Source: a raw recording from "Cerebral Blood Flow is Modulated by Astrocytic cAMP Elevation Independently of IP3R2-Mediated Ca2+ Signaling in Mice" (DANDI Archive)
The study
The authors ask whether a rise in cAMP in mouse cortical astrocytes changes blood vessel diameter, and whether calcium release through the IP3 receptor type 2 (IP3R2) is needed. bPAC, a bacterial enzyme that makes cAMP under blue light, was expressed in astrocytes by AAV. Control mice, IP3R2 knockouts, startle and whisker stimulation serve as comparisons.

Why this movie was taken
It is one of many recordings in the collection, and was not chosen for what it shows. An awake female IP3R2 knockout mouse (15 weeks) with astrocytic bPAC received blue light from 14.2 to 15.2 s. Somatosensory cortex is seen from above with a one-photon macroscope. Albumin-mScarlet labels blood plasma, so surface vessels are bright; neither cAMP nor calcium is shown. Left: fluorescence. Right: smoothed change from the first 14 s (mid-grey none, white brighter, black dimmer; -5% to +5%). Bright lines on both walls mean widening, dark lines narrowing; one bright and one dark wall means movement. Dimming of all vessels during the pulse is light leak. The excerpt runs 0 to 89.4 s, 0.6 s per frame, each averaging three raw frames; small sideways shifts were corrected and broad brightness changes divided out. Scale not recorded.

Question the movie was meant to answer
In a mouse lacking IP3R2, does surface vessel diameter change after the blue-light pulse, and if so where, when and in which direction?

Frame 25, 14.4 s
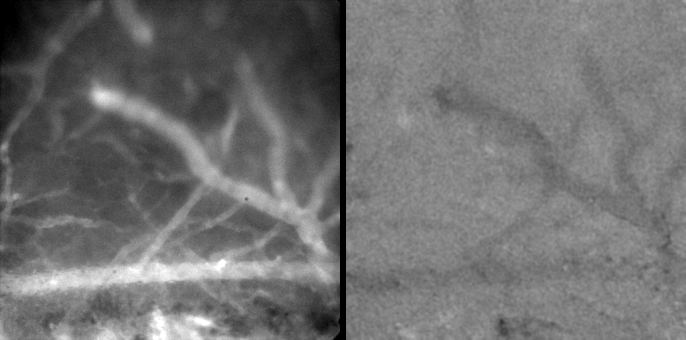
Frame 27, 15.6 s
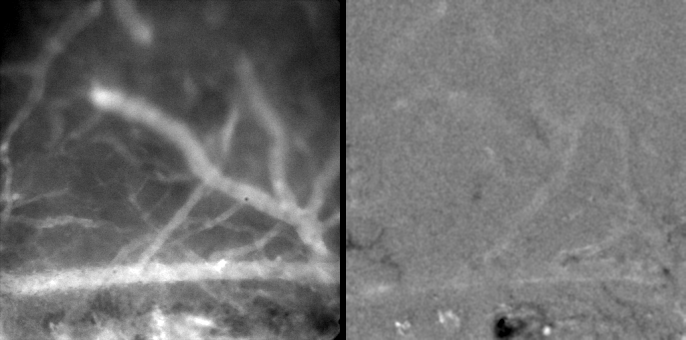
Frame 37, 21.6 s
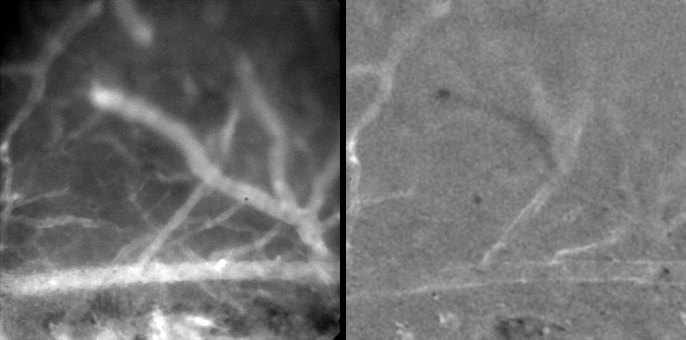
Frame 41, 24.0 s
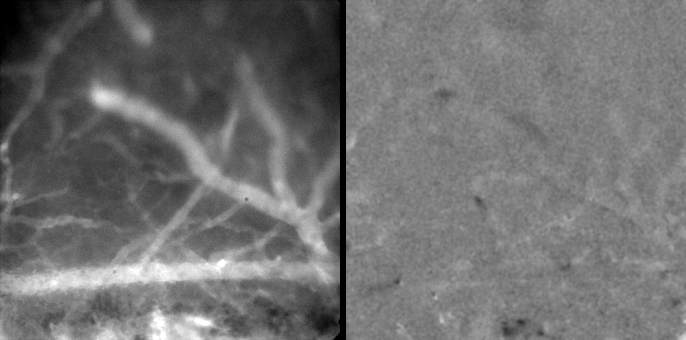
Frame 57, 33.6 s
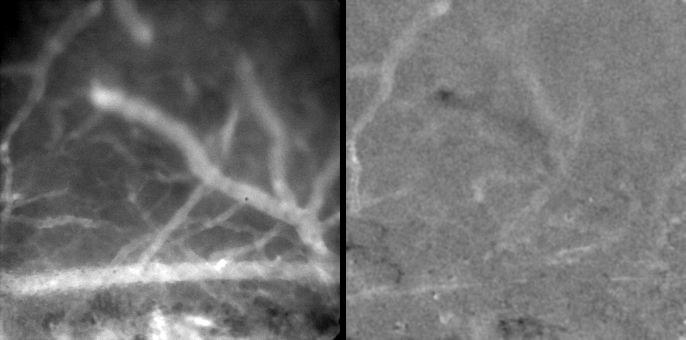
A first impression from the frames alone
The same displacement pattern appears around the light pulse and at 63 s, and arterioles widen both times. Seen: at 15.6 s the tissue beyond the trunk shows a dark patch flanked by bright patches. Nearly the same spatial pattern returns at 63.0-63.6 s with no light. Arterioles brighten at 15.6-18 s and again at 64.2-66.0 s. The first patch stays weakly dark through at least 33 s, and the second reverses to bright by 66 s and stays bright. Known: startle and locomotion move the brain and dilate pial arterioles in awake mice. Inference: the mouse may have made the same kind of movement at the flash and at 63 s, so the 63 s event acts as an unplanned light-free comparison that favours arousal or startle for part of the early dilation. The dark patch is already hinted at 14.4-15.0 s, where light leak confounds it.

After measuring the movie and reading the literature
Same edge pattern at light pulse and later
In one awake mouse, a patch at the edge of the window changed in nearly the same way just after a blue-light pulse and again 48 seconds later with no light; small arteries widened both times, but four of the seven clear widenings in the recording came without such a change, so the link to movement or startle is untested.

A reader saw the same dark-and-bright pattern beyond the trunk just after the blue pulse and at 63 s without light, with arterioles widening both times, and proposed a repeated movement that makes the second event a light-free comparison.

What speaks against the proposal comes first. Arteriole widening and the edge pattern are poorly paired: of 7 clear dilations, 3 follow a patch step of at least 2% and 4 do not; of 8 such steps, 3 are followed by a rise above the movie's 75th percentile, 1 above its 90th. The branch widens 8.1% near 41 s and 7.8% near 76 s with patch changes under 1%. Nor is the pattern clearly a displacement: sideways shift explains 1% of either map, and brightness, focus and shift together 9% and 19%. Needed tests cannot be run: behaviour record, unregistered frames, light without bPAC.

The recurrence itself is real, in 2 of 2 named events. The maps correlate 0.85, and their onset steps 0.77 against a quiet maximum of 0.59. About half of this is the strip's usual way of changing; removing it leaves 0.47-0.55. It is local and almost absent over the upper cortex. Saturation, duplicated frames and simulated registration error do not account for it; three-frame averaging limits the timing.

The sequels differ. The first patch fades over some 20 s; the second flips bright within 2 s and then returns near baseline, while a neighbouring spot stays bright. The branch widens 7.7% after light and 13.0% at 66 s. The patch hardly changes in the two lit frames and steps after them, which is late for a reflex to flash onset; its weak earlier form lies in the baseline range.

In the 5 other movies opened, 0 repeat the paired pattern, and 1 shows a light jump beyond its own 95th percentile. The same mouse's other session shows little. KO 409 dilates at light and during unlit movement at 78 s, a loose parallel.

So in this single trial, light is not needed for a dilation of this size. How much of the early one comes from arousal, vasomotion, cAMP or light itself stays open. The general point is already in print: awake control mice dilate to blue light with the same vessel label, put down to visual startle (PMC10487464), and fidgets dilate arteries (PMC8802326). The source paper could not be opened; its record lists startle as a comparison. What is left as new is small.

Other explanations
(1) Ongoing vasomotion coinciding by chance: 4 of 7 dilations lack a patch step and the light-linked rise is at the 90th percentile of this movie. About 35% as the whole account of 16-22 s.
(2) bPAC-made cAMP: index mean 0.56 at 16-22 s and at 34-60 s versus -0.03 before, width +4.3% and +4.1%; bleaching or drift could add to it. Not excluded, about 35% as a contributor; the 63 s event cannot size it.
(3) Direct photodilation (PMC5290324): about 15% as contributor; cannot explain 63 s.
(4) Local change in brightness or reflection at the bone edge, or tilt out of plane, rather than sideways displacement: about 50% as the nature of the patch; the brightness term fits better than shift but leaves most unexplained. It may still accompany movement.
(5) Arterioles pushing tissue (PMC7441569): patch and arteriole index correlate weakly in quiet time, |r|<=0.31. About 10%.
(6) Light leak making the patch: it hardly changes in lit frames and recurs unlit. Under 5%.
(7) Whole-field registration residue: best simulated shift (up to 0.4 px per axis) correlates only 0.09 and 0.11 with the two maps. Under 5%.

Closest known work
PMC10487464 (opened at keyword passages) is nearest. Same: albumin-mScarlet, awake mice, thinned skull, blue LED; arterioles rose 14.5% in Opto-alpha1AR and 17.9% in control mice, attributed to visual sensing and startle-related activity. Differs: 3 s light, different opsin, no edge pattern in the passages read. Left as new: only that one recording shows a recurring edge pattern once with and once without light.
PMC8802326 (opened at keyword passages): movement, including brief twitches, and whisking dilate arteries and confound evoked signals. Differs: no such pattern.
PMC5290324 (opened at keyword passages): light alone dilates vessels in naive animals by acting on smooth muscle; not movement.
PMC7441569 (opened at keyword passages): tissue moves with arteriole dilation in locomoting mice; radial and local, unlike this edge patch.
PMC11931294, PMC4181491 (not opened, abstract openings only): locomotion changes dural and cerebral vessels.

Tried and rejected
Saturation and duplicated frames. Light leak. The strip's usual mode as the sole reason for the likeness: reduced it, did not abolish it. Field-wide repeat: not found, r=0.12. Patch-arteriole coupling in quiet time: weak. Sideways shift, focus and brightness as full models: together 9% and 19% of the two strip maps. Whole-field registration error: rejected. A block-shift detector found no outlying step in the main movie, ranked its light jump 0.78, and gave light-versus-largest-later vectors r=0.39, below the null 95th percentile 0.41; it does flag the movement near 78 s in KO 409. The first shift script failed on a software argument; its replacement recovered an injected 0.3/-0.2 px shift as 0.31/-0.20.
PROCESSING: the frames are registered, divided by broad brightness and averaged in threes. Registration or the division is unlikely to make a repeat this local, but division could alter its amplitude, and 0.6 s frames blur which change came first. The excerpt holds one pulse.

